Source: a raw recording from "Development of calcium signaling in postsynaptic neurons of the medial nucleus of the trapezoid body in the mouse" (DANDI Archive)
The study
The medial nucleus of the trapezoid body (MNTB) is an auditory brainstem relay of glycinergic neurons, each driven by a giant glutamatergic synapse, the calyx of Held. The authors image calcium in slices from mice aged one day to three weeks, spanning hearing onset (about day 12), while giving transmitter receptor agonists or trains of electrical stimuli.

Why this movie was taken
It is one of many recordings made to compare receptor-driven calcium signals across ages. Here AMPA, an agonist of AMPA-type glutamate receptors, is applied to a slice from a female mouse at postnatal day 14. Times and doses of application are not stored. Widefield GCaMP fluorescence brightens as calcium rises. Left: fluorescence, fixed contrast, not bleach-corrected. Right: dF/F against the first 40 s, roughly bleach-corrected; dark grey is no change, black -6.8%, white +20.4%. Background is not subtracted and motion is not corrected: paired light and dark edges suggest movement, slowly darkening cells may be bleaching, and horizontal bands or uniform shifts may be optical. The clip runs 0 to 595.1 s in 100 frames, about 6 s apart (every second raw frame), binned 4x4. Scale is not recorded; the view may be rotated or mirrored.

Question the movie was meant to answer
Does calcium-indicator fluorescence in MNTB cells change during the AMPA recording at this age, and if so when, where and in which direction?

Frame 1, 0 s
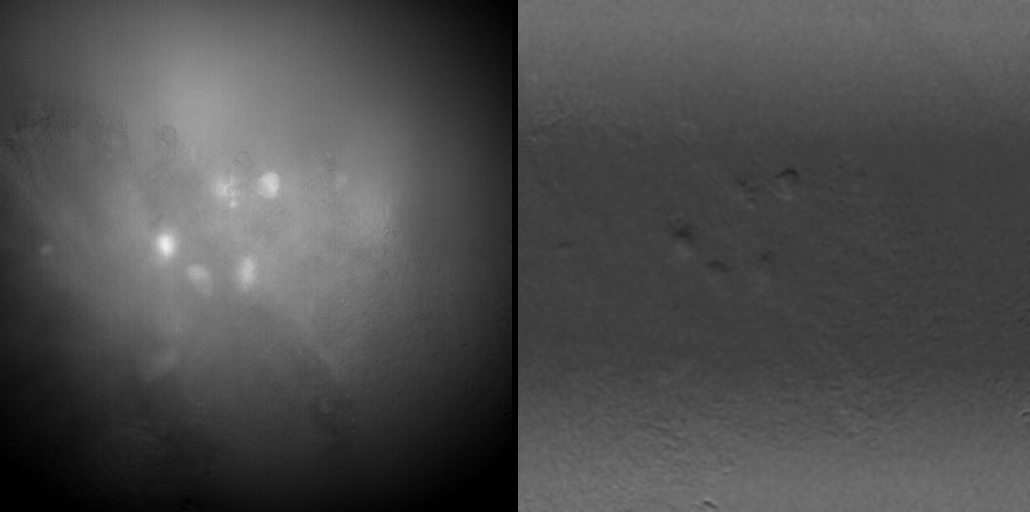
The principal neurons of the MNTB are compact, round inhibitory cells that turn input from the opposite ear into precisely timed glycine release. Each is normally driven by one calyx of Held, whose glutamate opens fast AMPA receptors on the soma. The resulting depolarization opens voltage-gated calcium channels, and calcium may also pass through AMPA receptors lacking the GluA2 subunit; pumps, exchangers and buffers then clear it. Applied AMPA bypasses the calyx and acts directly on receptors, though it could also excite neighbouring cells. At P14, just after hearing onset, known work shows these neurons have faster AMPA receptors and stronger potassium currents than in the first postnatal week, which could limit how much calcium a depolarization admits.

The neurons appear to be in their starting state, with no recognizable calcium response. About five somata stand out in GCaMP fluorescence from a diffusely glowing slice, with fainter ones nearby. Their brightness could reflect strong expression, shallow depth or raised resting calcium in stressed cells; one frame cannot separate these. In dF/F each bright soma has a dark edge on the same side, some with a paler opposite edge, so the tissue sits slightly displaced from its baseline average rather than the cells having lost calcium.

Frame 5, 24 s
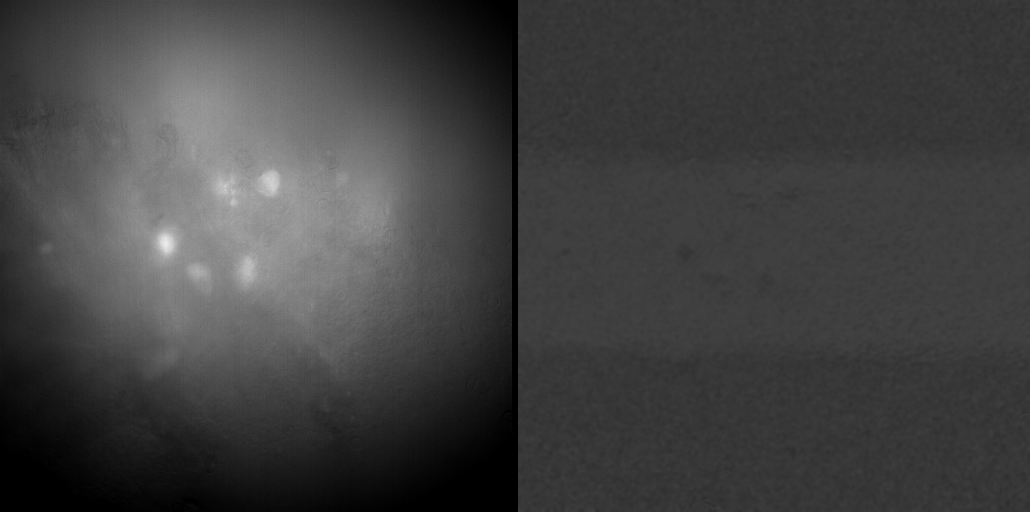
The neurons remain at rest: none of the bright somata gains GCaMP fluorescence over these 24 s, so there is no sign yet that AMPA receptors have been driven hard enough to raise calcium. The dark and pale edges around the somata fade steadily and are almost gone by 18 s, which supports the earlier reading that the slice was slowly shifting rather than its cells losing calcium. This interval lies inside the dF/F baseline, however, so some of that flattening is built in, and a small, slow drift in calcium could be hidden.

At 24 s the brightest soma and a few neighbours look very slightly darker than the tissue around them. Bleaching of strongly expressing cells or continued drift probably explains this better than a fall in calcium, because the change is tiny. The broad bands change level across cells and background alike, so they are optical rather than neuronal.

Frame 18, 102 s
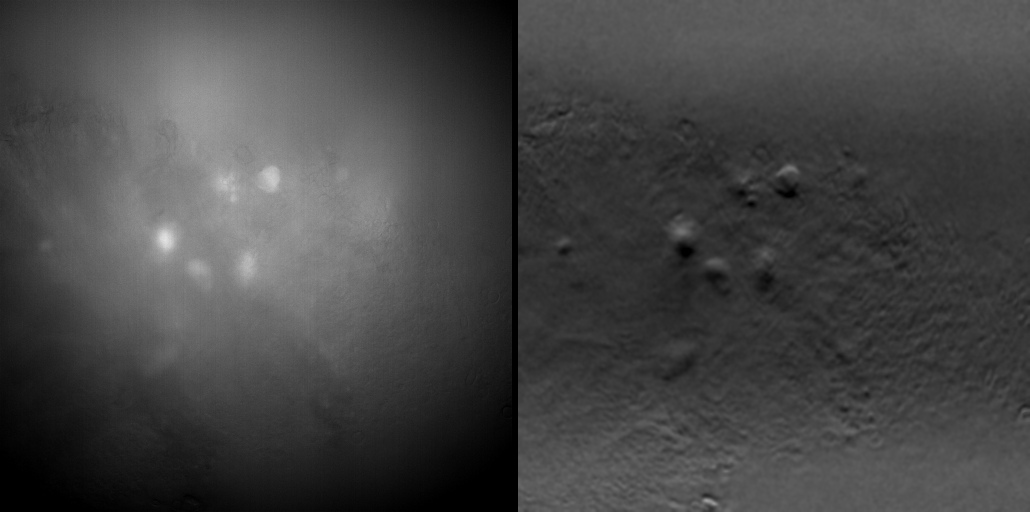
The neurons still show no recognizable calcium response through 102 s. No soma brightens as a whole in GCaMP fluorescence, as would be expected if AMPA receptors were strongly depolarizing the cells and opening their calcium channels. Either AMPA has not reached these cells, or any calcium entry is too small or too quickly cleared to register here; without an application time, the two cannot be separated.

Instead the whole slice keeps creeping in one direction. Every bright soma gains a pale leading edge and a dark trailing edge from 36 s on, deepening steadily, and non-cellular tissue texture does the same. The fading of edges by 18 s was therefore probably the slice passing through its average baseline position, not settling.

The dark edges slightly outweigh the pale ones, and tissue around the somata also darkens, which suits bleaching or uneven illumination better than a calcium fall. Changes of a few percent inside a soma could be masked.

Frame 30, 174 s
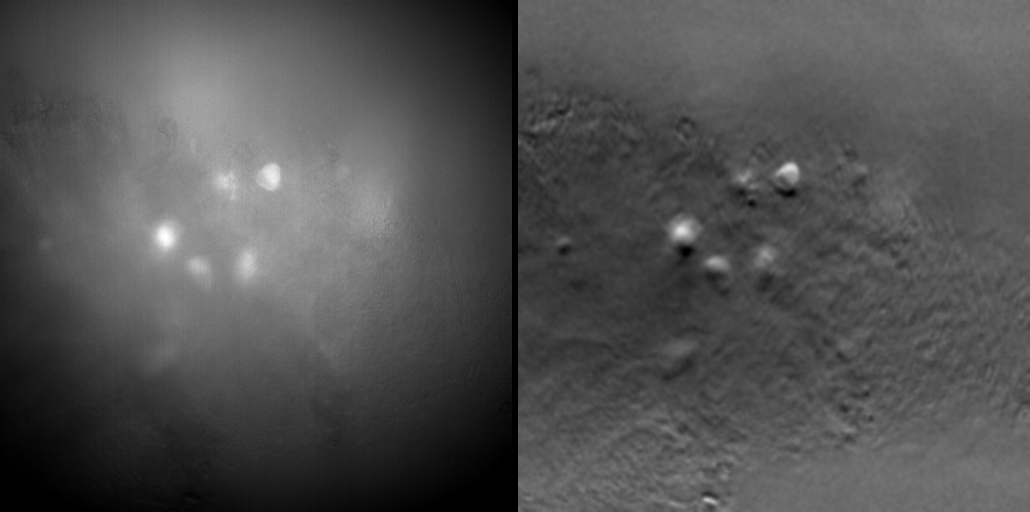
The MNTB neurons now begin a real calcium response. Up to 162 s they barely changed apart from the steady creep of the slice and slight fading. At 168 s the upper right soma and the two lower ones lead, and by 174 s all five stand roughly 20 to 45% further above their surroundings in GCaMP fluorescence than before. The pale area spreads across the strongest cells and shrinks their dark trailing edges. Movement alone would deepen both edges, so the net gain points to calcium entry.

Onsets within about 6 s of each other fit AMPA reaching the cells and depolarizing them, probably opening voltage-gated calcium channels, with possible entry through GluA2-lacking receptors. Which route dominates cannot be told here, and application time is unknown.

A diffuse patch beside the upper right cell also brightens, starting by 168 s, and the tissue on that side lightens before the tissue on the left-hand side. A drug front crossing the slice could produce this order, with out-of-focus neurons or neuropil supplying the diffuse glow. The small outlying bright spot shows no clear gain.

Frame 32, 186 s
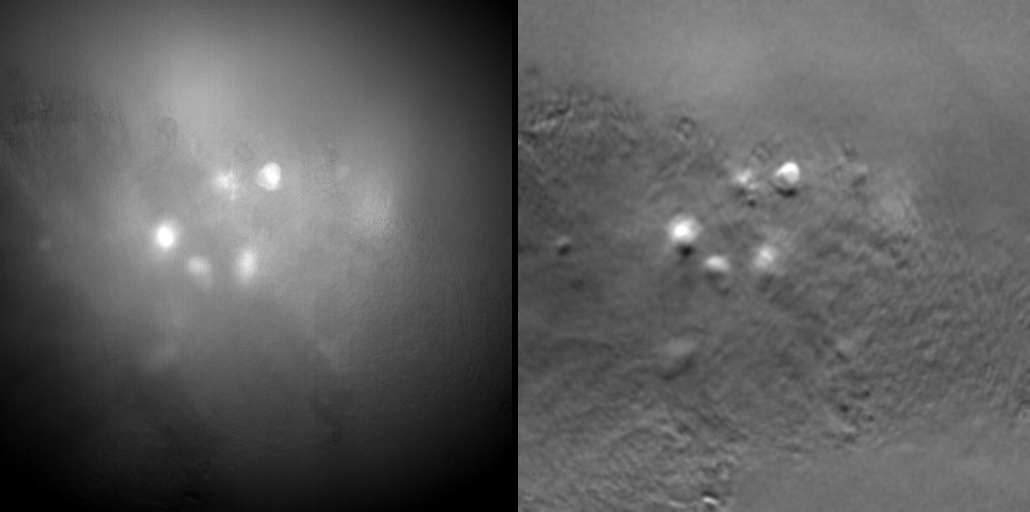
The MNTB neurons are still gaining calcium, and the rise is gradual rather than a single brief transient. From 174 to 186 s the responding somata brighten step by step in GCaMP fluorescence, until they stand roughly 40 to 60% further above their surroundings than before the response. The right-hand lower cell makes the largest newer gain. The dark trailing edges shrink further although the slice has not moved back, which supports calcium entry over drift.

A climb over more than 10 s is far slower than AMPA receptor gating, so it probably follows the drug's build-up in the tissue. AMPA receptors desensitize, but a small remaining current could hold the cells depolarized and keep calcium entry ahead of clearance.

The tissue between and around the cells lightens too, by a few percent, and this glow spreads over more than 10 s from the side of the diffuse patch toward the left-hand side. It lags the somata beside it. A graded, travelling rise of this kind is hard to explain by a lamp change and fits AMPA spreading through the slice and raising calcium in deeper neurons, neuropil or other indicator-bearing cells. More than half of each soma's raw gain is therefore shared with its surroundings. The small outlying spot still shows no clear response of its own.

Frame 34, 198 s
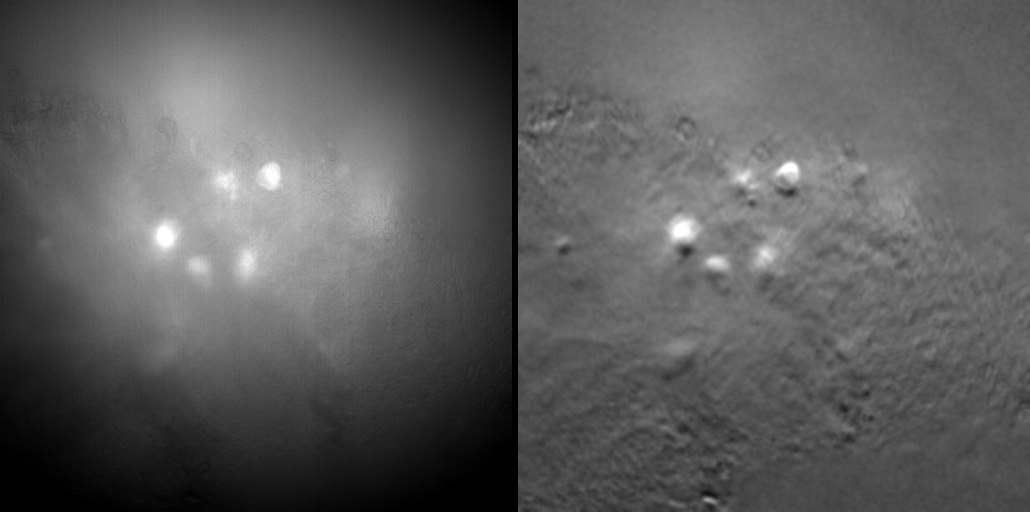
The MNTB neurons reach their calcium peak near 186 s and then begin to slip, while the tissue around them keeps brightening. From 186 to 198 s the somata stay bright in raw GCaMP fluorescence, but the two lower cells and the upper right one stand slightly less far above their surroundings, falling from about 60% to a little over 50% above their earlier contrast. The left-hand soma is near the top of the display, so its plateau cannot be read in detail.

Calcium entry and clearance by pumps and exchangers are therefore close to balance in the somata, probably with AMPA still present and a partly desensitized current keeping the cells depolarized. Slow indicator kinetics alone would be unlikely to hold the signal this long.

Tissue among and beside the cells gains about another 2% over these 12 s. Because this continues the spreading glow, slower calcium rises in neuropil or deeper cells probably contribute, along with scattered light. The simultaneous darkening far above and far below the group is different: it follows horizontal bands, equal on both sides, and is optical. The small outlying spot keeps only its paired drift edges.

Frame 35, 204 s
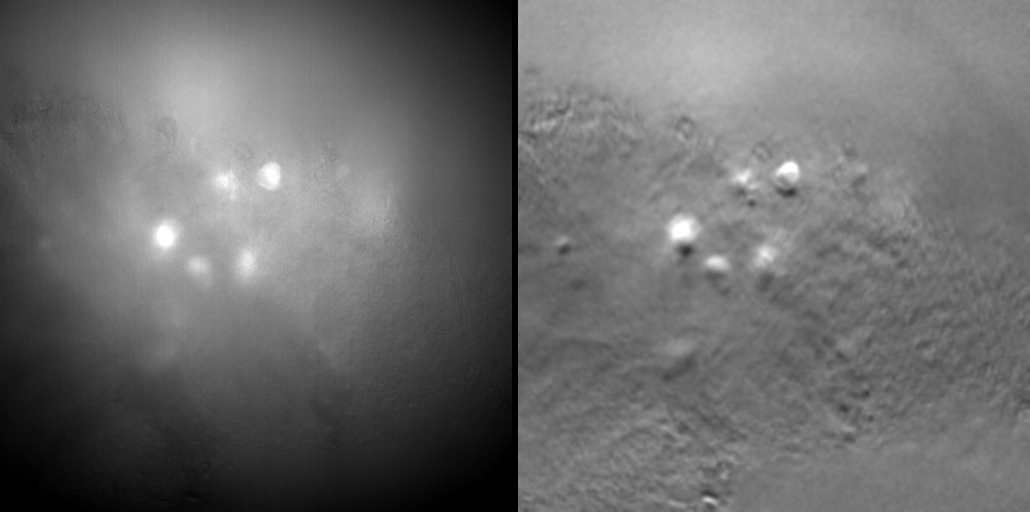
The MNTB neurons keep their calcium well raised between 198 and 204 s, with at most a slight further loss. The same five somata stay bright in GCaMP fluorescence and no additional soma joins them. Their raw level still edges up, but only because the tissue around them brightens by about as much; measured against those surroundings the lower and upper right cells are a little below their peak. Calcium entry and clearance therefore still seem nearly matched, probably because AMPA remains in the tissue and keeps the cells modestly depolarized. The centres of the two strongest somata reach the top of the display, so small changes there are hidden.

The glow among the cells has nearly levelled off, about 9% above its level just before the response, which suggests that the slower signal from neuropil or deeper cells is close to its maximum. The much larger lightening above and far below the group within this one step is the reversal of the band seen at 198 s, and is optical. The small outlying spot still shows only its drift edges.

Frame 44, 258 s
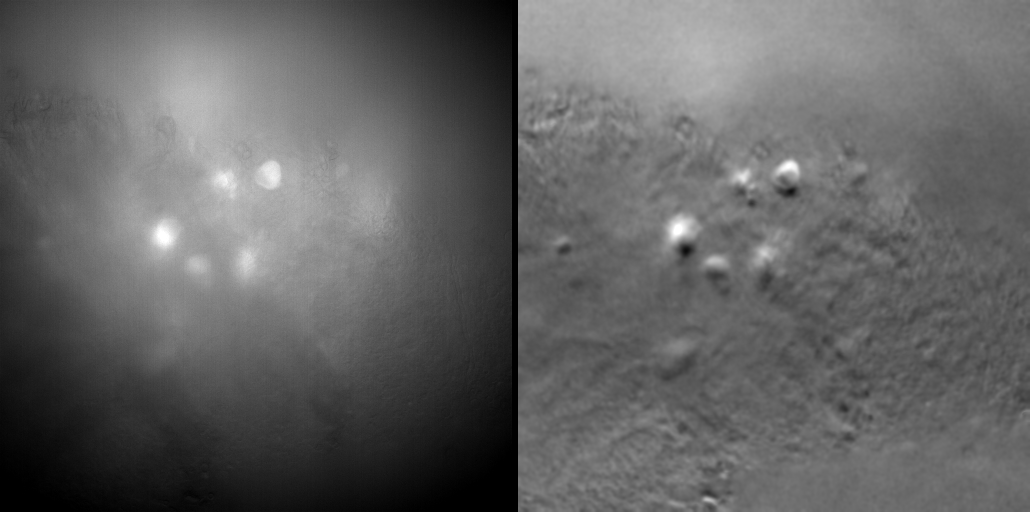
The MNTB neurons are now slowly losing part of the calcium they gained. Raw GCaMP fluorescence falls step by step in the responding somata from about 216 to 258 s. The lower cells and the upper right one, which stood about half again above their earlier contrast at 204 s, stand only about 30% above it by 258 s. Their pale areas fade and the dark trailing edges deepen again. Further drift alone would strengthen both edges, so this points to a net fall, although bleaching and slight blurring probably contribute.

The diffuse glow of the surrounding tissue peaks at about 210 to 216 s and declines alongside the somata, so the whole stimulated network seems to be recovering rather than the bright cells alone. Pumps and exchangers now outpace calcium entry. AMPA washing out would explain this, but so would deeper receptor desensitization or calcium-channel inactivation with the drug still present. A decline over tens of seconds is much slower than GCaMP decay, so the stimulus itself is probably fading slowly. The left-hand soma appears to keep most of its signal, but its peak was cut off by the display, so different recovery rates cannot be claimed.

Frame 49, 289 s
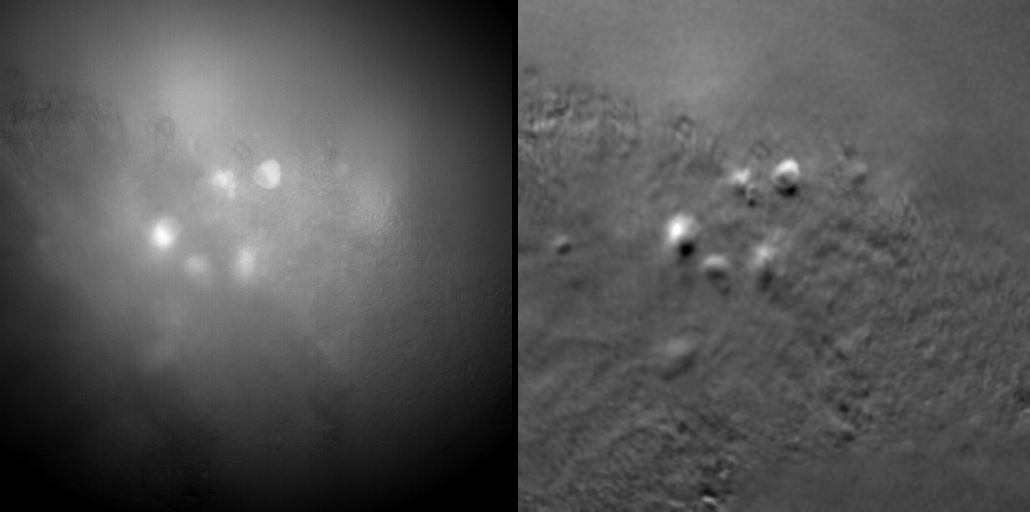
The MNTB neurons lose only a little further calcium over this interval, and all five somata remain above their starting state. From 258 to 289 s the lower cells, the upper right cell and the left-hand one each give up a few more percent of their excess GCaMP fluorescence, yet still stand roughly a quarter to a third further above their surroundings than before the response. The pale leading and dark trailing edges make the weaker cells look recovered, but these edges come from the displaced slice and hide the excess that remains.

Calcium entry and clearance are therefore almost matched again at a lower level, probably through a small persistent AMPA current or slow recovery of the cells. The tissue around the somata dims by about 1.5% as its diffuse glow also keeps declining, with bleaching probably contributing. No cell starts a new rise. The larger dimming far above and far below the group is banded, spans the whole width and ignores cell borders, so it is optical.

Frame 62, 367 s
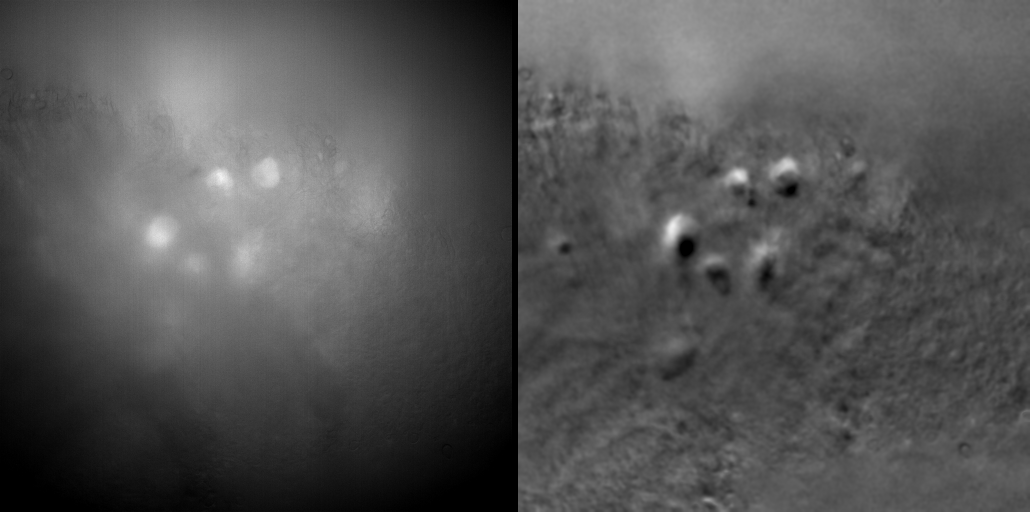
The MNTB neurons show no new calcium rise, and what remained of the response is fading while the slice also changes focus. From 289 to 367 s the left-hand soma's pale area narrows to a leading crescent while its dark trailing patch grows, and the two lower cells become mostly dark with a thin pale rim. Their contrast with the surrounding tissue drops back close to its level before the response. Because the same somata broaden as they dim, blur and calcium loss cannot be separated cell by cell.

The slice now shifts sideways as well as continuing its earlier creep. The upper left cell shows the focus change from the other direction, tightening from a broken cluster into a single brighter shape, so the tissue is tilting or deforming.

Some calcium clearance is probably included, as the diffuse glow around the cells falls by another 1 to 2% over the same time and is less affected by blur. Pumps and exchangers would complete such a recovery as AMPA current weakens, though bleaching adds to the dimming. Dark patches need not mean calcium below its starting level.

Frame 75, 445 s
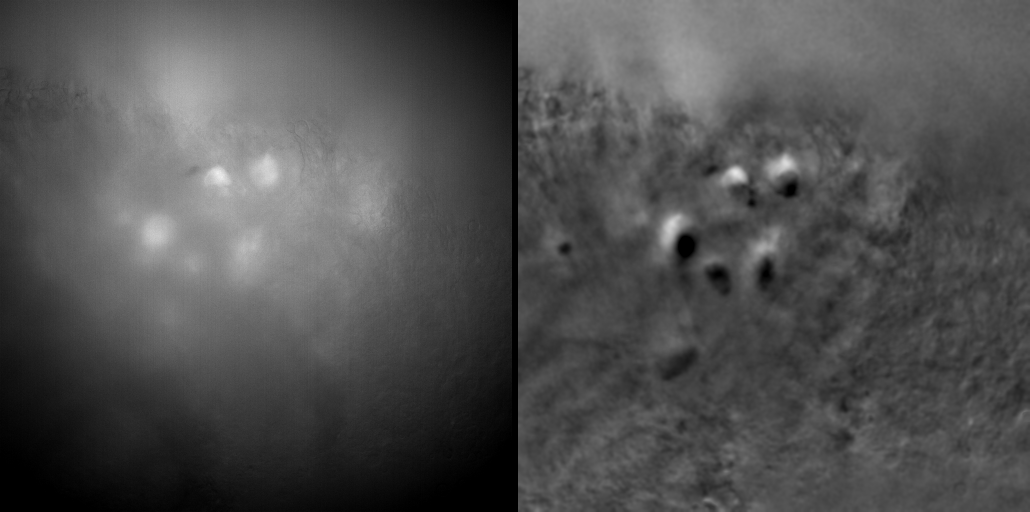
The MNTB neurons show no second shared calcium rise through 445 s; the slice is mainly continuing to move and change depth. Pale leading and dark trailing edges persist around the bright somata. The smaller lower cell loses its pale rim and becomes almost wholly dark, probably through defocus or bleaching as much as any last calcium clearance.

The upper right soma alone regains a little contrast at about 420 to 445 s. A small calcium rise in that one cell is possible, but its outline changes and spreads at the same time, so a different depth of the cell, or a neighbour beneath it, coming into view is more likely. A faint, blurred patch also emerges gradually beside the left-hand soma, away from the main group. It could be another neuron gaining calcium, but the left-hand soma blurs and broadens over the same period, so an out-of-focus cell coming into view again fits better. The tissue therefore probably tilts or deforms rather than simply sliding.

Without an abrupt change shared by the cells, nothing here indicates renewed AMPA receptor drive. Whether calcium has fully returned to baseline can no longer be judged, because the starting image no longer matches the same cells.

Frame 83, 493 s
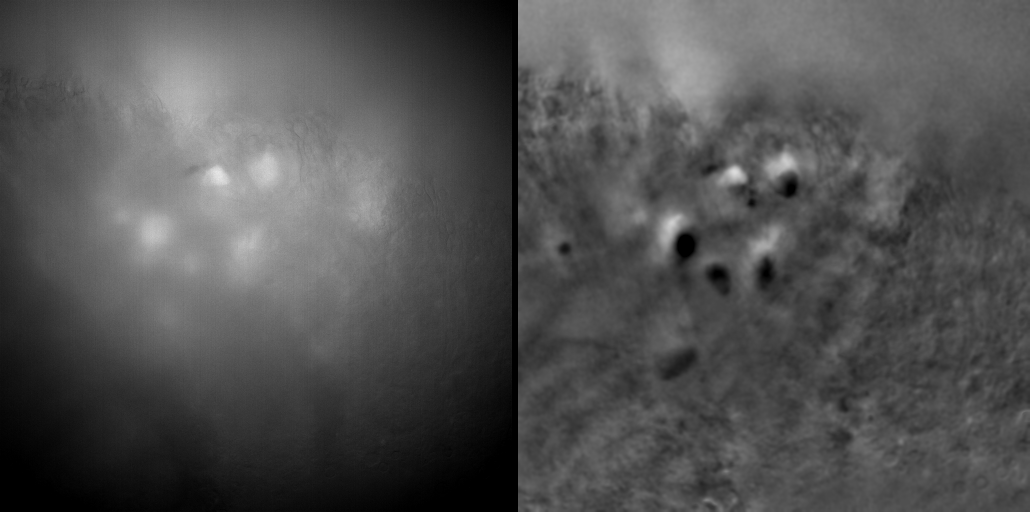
The MNTB neurons show no sign of a calcium rise between 445 and 493 s. Each bright soma keeps nearly the same pale leading and dark trailing edges. The left-hand, lower and upper right cells lose a little more contrast with their surroundings, but their outlines are broadening or already blurred, so slow defocus explains this better than calcium clearance. The faint patch beside the left-hand soma becomes only marginally clearer, without the abrupt onset of a neuron starting to respond.

This argues against a second wave of AMPA receptor drive and against frequent, large spontaneous calcium rises, although brief ones could fall between frames. The cells have probably settled into a steady balance of calcium entry and clearance. Whether that balance matches their starting level, or a small persistent AMPA current keeps it slightly raised, cannot be told, because the remaining contrast mostly reflects displaced and defocused tissue.

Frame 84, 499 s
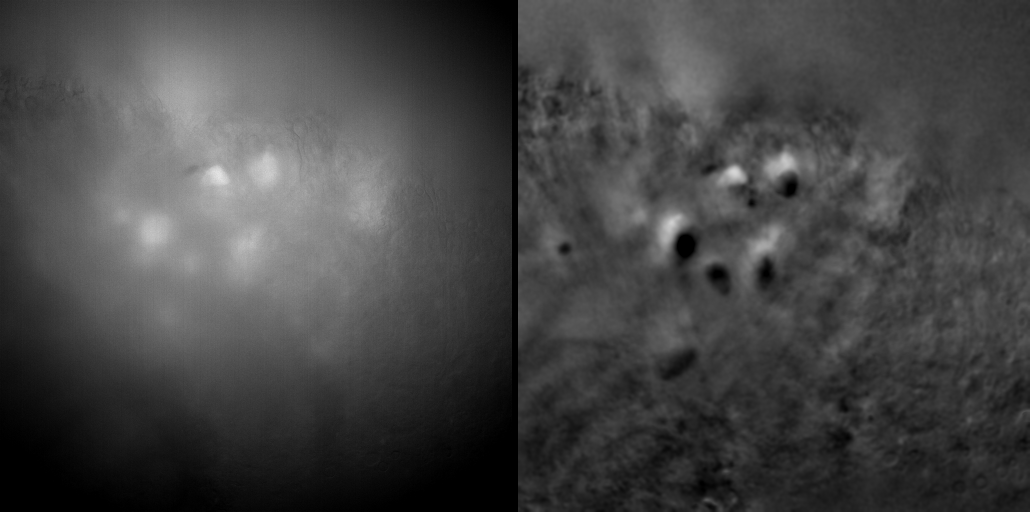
The MNTB neurons did not visibly change their calcium between 493 and 499 s. Each bright soma keeps the same pale leading and dark trailing edges, and none gains or loses GCaMP fluorescence separately from the tissue around it. Even the blurred patch beside the left-hand soma and the dark oblong area below the group, probably the displaced outline of a deeper structure, keep their shape.

Tissue far above and far below the cell group darkens by nearly 5% within this one 6 s step, but the tissue level with most of the somata changes by only a tenth of a percent or so. The dark bands are equal on both sides and fade smoothly toward the middle, a pattern set by the camera or lamp rather than by any cell group, so neither calcium clearance nor bleaching explains it. The cells themselves lie mostly in the undisturbed middle and still appear to be in a steady balance of calcium entry and clearance, with no sign of renewed AMPA receptor drive.

